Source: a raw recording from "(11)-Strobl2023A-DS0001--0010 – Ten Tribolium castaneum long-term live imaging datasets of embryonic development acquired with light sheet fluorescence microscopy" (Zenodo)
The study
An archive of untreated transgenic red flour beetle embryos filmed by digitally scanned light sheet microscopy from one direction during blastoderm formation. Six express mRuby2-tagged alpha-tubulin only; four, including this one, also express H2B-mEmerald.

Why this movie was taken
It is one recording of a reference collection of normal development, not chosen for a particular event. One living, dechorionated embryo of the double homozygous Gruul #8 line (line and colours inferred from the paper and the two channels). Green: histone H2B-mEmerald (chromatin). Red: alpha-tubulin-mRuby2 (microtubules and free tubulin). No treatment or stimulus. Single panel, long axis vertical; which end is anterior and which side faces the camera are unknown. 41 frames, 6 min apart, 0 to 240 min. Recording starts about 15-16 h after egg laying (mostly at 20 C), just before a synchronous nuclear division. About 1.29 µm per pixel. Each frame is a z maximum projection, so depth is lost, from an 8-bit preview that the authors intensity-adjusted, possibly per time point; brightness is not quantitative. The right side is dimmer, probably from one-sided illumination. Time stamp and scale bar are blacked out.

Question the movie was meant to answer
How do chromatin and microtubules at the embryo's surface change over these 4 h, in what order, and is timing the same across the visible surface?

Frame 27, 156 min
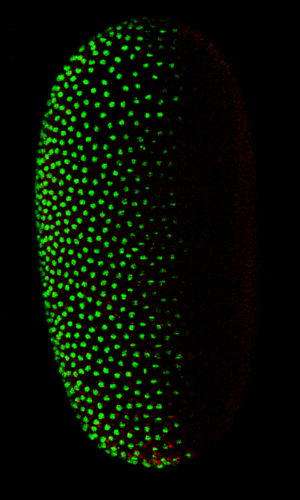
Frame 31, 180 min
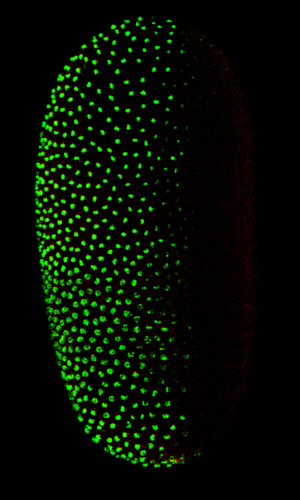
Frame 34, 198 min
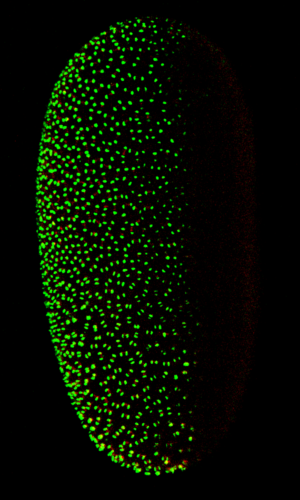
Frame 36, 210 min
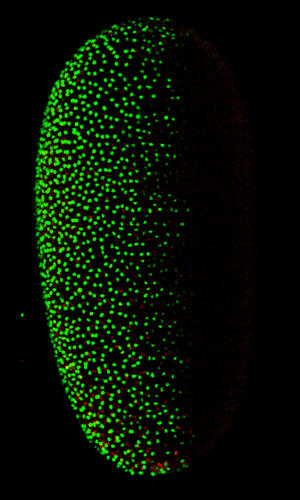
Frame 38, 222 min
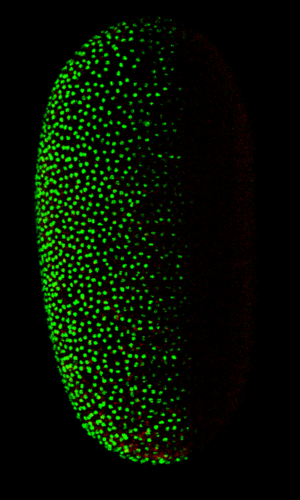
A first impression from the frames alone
Mitotic entry starts at both ends in the third division, but anaphase still runs from one end. Seen: at 180 min nuclei in the leading half are compact, those in a band of the trailing half are hollow prophase shells, and those near the trailing tip are compact again. At 192 min sister sets are separating only in roughly the leading half, and the trailing tip still holds plates. At 198 min the trailing nuclei are just splitting and a few at the tip look single. In the second division the trailing tip was the least condensed region (78 min), so the second start is new in this cycle. Inference: the tip gained an earlier local Cdk1 trigger, or an earlier end to replication, without an earlier APC/C trigger. Its nuclei then spent longer between condensation and anaphase than those in the hollow band. Established: Drosophila mitotic waves can enter from both poles, but entry and exit waves are usually expected to follow one another. A local difference between them would suggest that exit timing is set separately, for example by the spindle checkpoint or a distant APC/C source. Tilted shells at the curved tip could look like bars, but the contrast was absent six minutes earlier.

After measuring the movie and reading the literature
Late beetle nuclear division wave starts at both ends
In one beetle embryo, in one of the two later rounds of division checked, nuclei near the lagging tip start dividing before the band next to them and also pull their chromosomes apart slightly ahead of it, so there is no sign that start and finish are timed separately, except possibly in a few unreadable nuclei at the rim.

What could not be tested comes first. Frames are 6 min apart, so the time from entry to anaphase cannot be measured per nucleus; the outermost rim could not be read (3 of 10 plates linked to daughters); and coupled entry and exit was measured in one embryo and one division only.

Nuclei in the early beetle embryo share cytoplasm and divide in waves. The first reader saw the trailing tip condense early in the third filmed division, yet thought that chromosome separation still ran from the leading end alone.

The first half holds. At 180 min the leading half is compact, a band at y300-390 is hollow, and the tip is intermediate. Tip nuclei (n=16) have a lower ring-to-centre ratio than band nuclei (n=78), 0.44 vs 0.50 (p=0.005), though area is not significantly different (p=0.085). No difference is found at 168, 174 or 186 min. Tubulin contrast agrees, but the tip was already redder at 174 min.

The second half does not hold over y405-440. At 192 min anaphase had not reached the trailing half, so that frame cannot order tip and band. At 198 min sister separation is smallest in the band and larger towards the tip: 4.77 (54 pairs) vs 5.67 px (23 pairs), p=0.0014; by daughter shape alone 4.98 (36) vs 5.50 px (25), p=0.009, with a confidence interval reaching 0.03 px. An earlier, cruder pairing showed no clear rise at y430. So the band, last to enter, is also last to separate. Maximum projection foreshortens distances at the curved tip, which would hide this rise rather than make it; projection can, however, overlap nuclei or hide end-on pairs at the rim. Display scaling bears on brightness, not on distance.

In 1 of 3 other embryos (DS0008) anaphase has two sources: 16, 12, 4 and 32 pairs in successive bins at 228 min. Two-source entry there is visible only by eye; its binned profile is nearly flat. DS0007 and DS0010 show no clear second terminal source.

The source paper names the 10th to 12th waves but, in the passages read, not their origin. In Drosophila, metaphase and anaphase onsets both travel from the two poles, not necessarily starting together, with identical patterns. What is left as new is one Tribolium embryo with this pattern, absent one division earlier.

I conclude, by inference, that this is a two-source wave whose anaphase follows entry (about 0.7). The cause, whether Cdk1 trigger, replication or checkpoint, is untested.

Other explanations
1. Early entry without early anaphase at the tip (first reader): predicts tip separation equal to or below the band; two methods show the opposite (23 and 25 tip pairs), the crude first pairing is neutral. It survives for the rim, where 7 of 10 plates were not linked; those singles may be end-on spindles or late nuclei. About 0.2, mostly for the rim.
2. Tilted or edge-on shells: absent at 168, 174 and 186 min and persists with edge exclusion. About 0.05.
3. Display scaling, saturation or illumination: it cannot easily create a within-frame change in shape and sister distance; peak brightness is affected by saturation (0.7% of pixels at frame 31). Under 0.05.
4. Local Cdk1 trigger, earlier end of replication, checkpoint: none testable here.

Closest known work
Nearest, PMC3813724 (opened at passages): Drosophila; metaphase and anaphase onsets each form two wavefronts, one from each pole, not necessarily starting together, with identical patterns. Same: two sources, unequal start, anaphase following the entry pattern. Differs: species, fast imaging, measured speeds. Left as new: one Tribolium embryo with this pattern, and its absence one division earlier.
PMC10602009 (opened at passages): source paper, no geometry in the passages read. PMC12705995 (opened at passages): Tribolium, an atypical proliferation pattern in the 12th wave of one embryo, origin not analysed in the passages read. PMC13569860 (opened at passages): Tribolium gastrulation, nothing relevant found. PMC3616919 (abstract only): Drosophila waves initiate at the poles. PMC9259616 (abstract only): cricket, cycle length co-varies with density.

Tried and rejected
Simple nearest-neighbour pairing in 35 px bins was noisy with few pairs and gave no clear rise at y430; replaced by linked plate-to-pair matching and daughter-shape pairing. A first matching script failed with a code error. Linked matching failed on the second division (0.1-0.4 paired in most bins) and is not used. A second terminal source in DS0007 and DS0010 was looked for and not found. The DS0008 entry profile did not measurably resolve two sources. Tubulin midzone timing was not used because red fades.

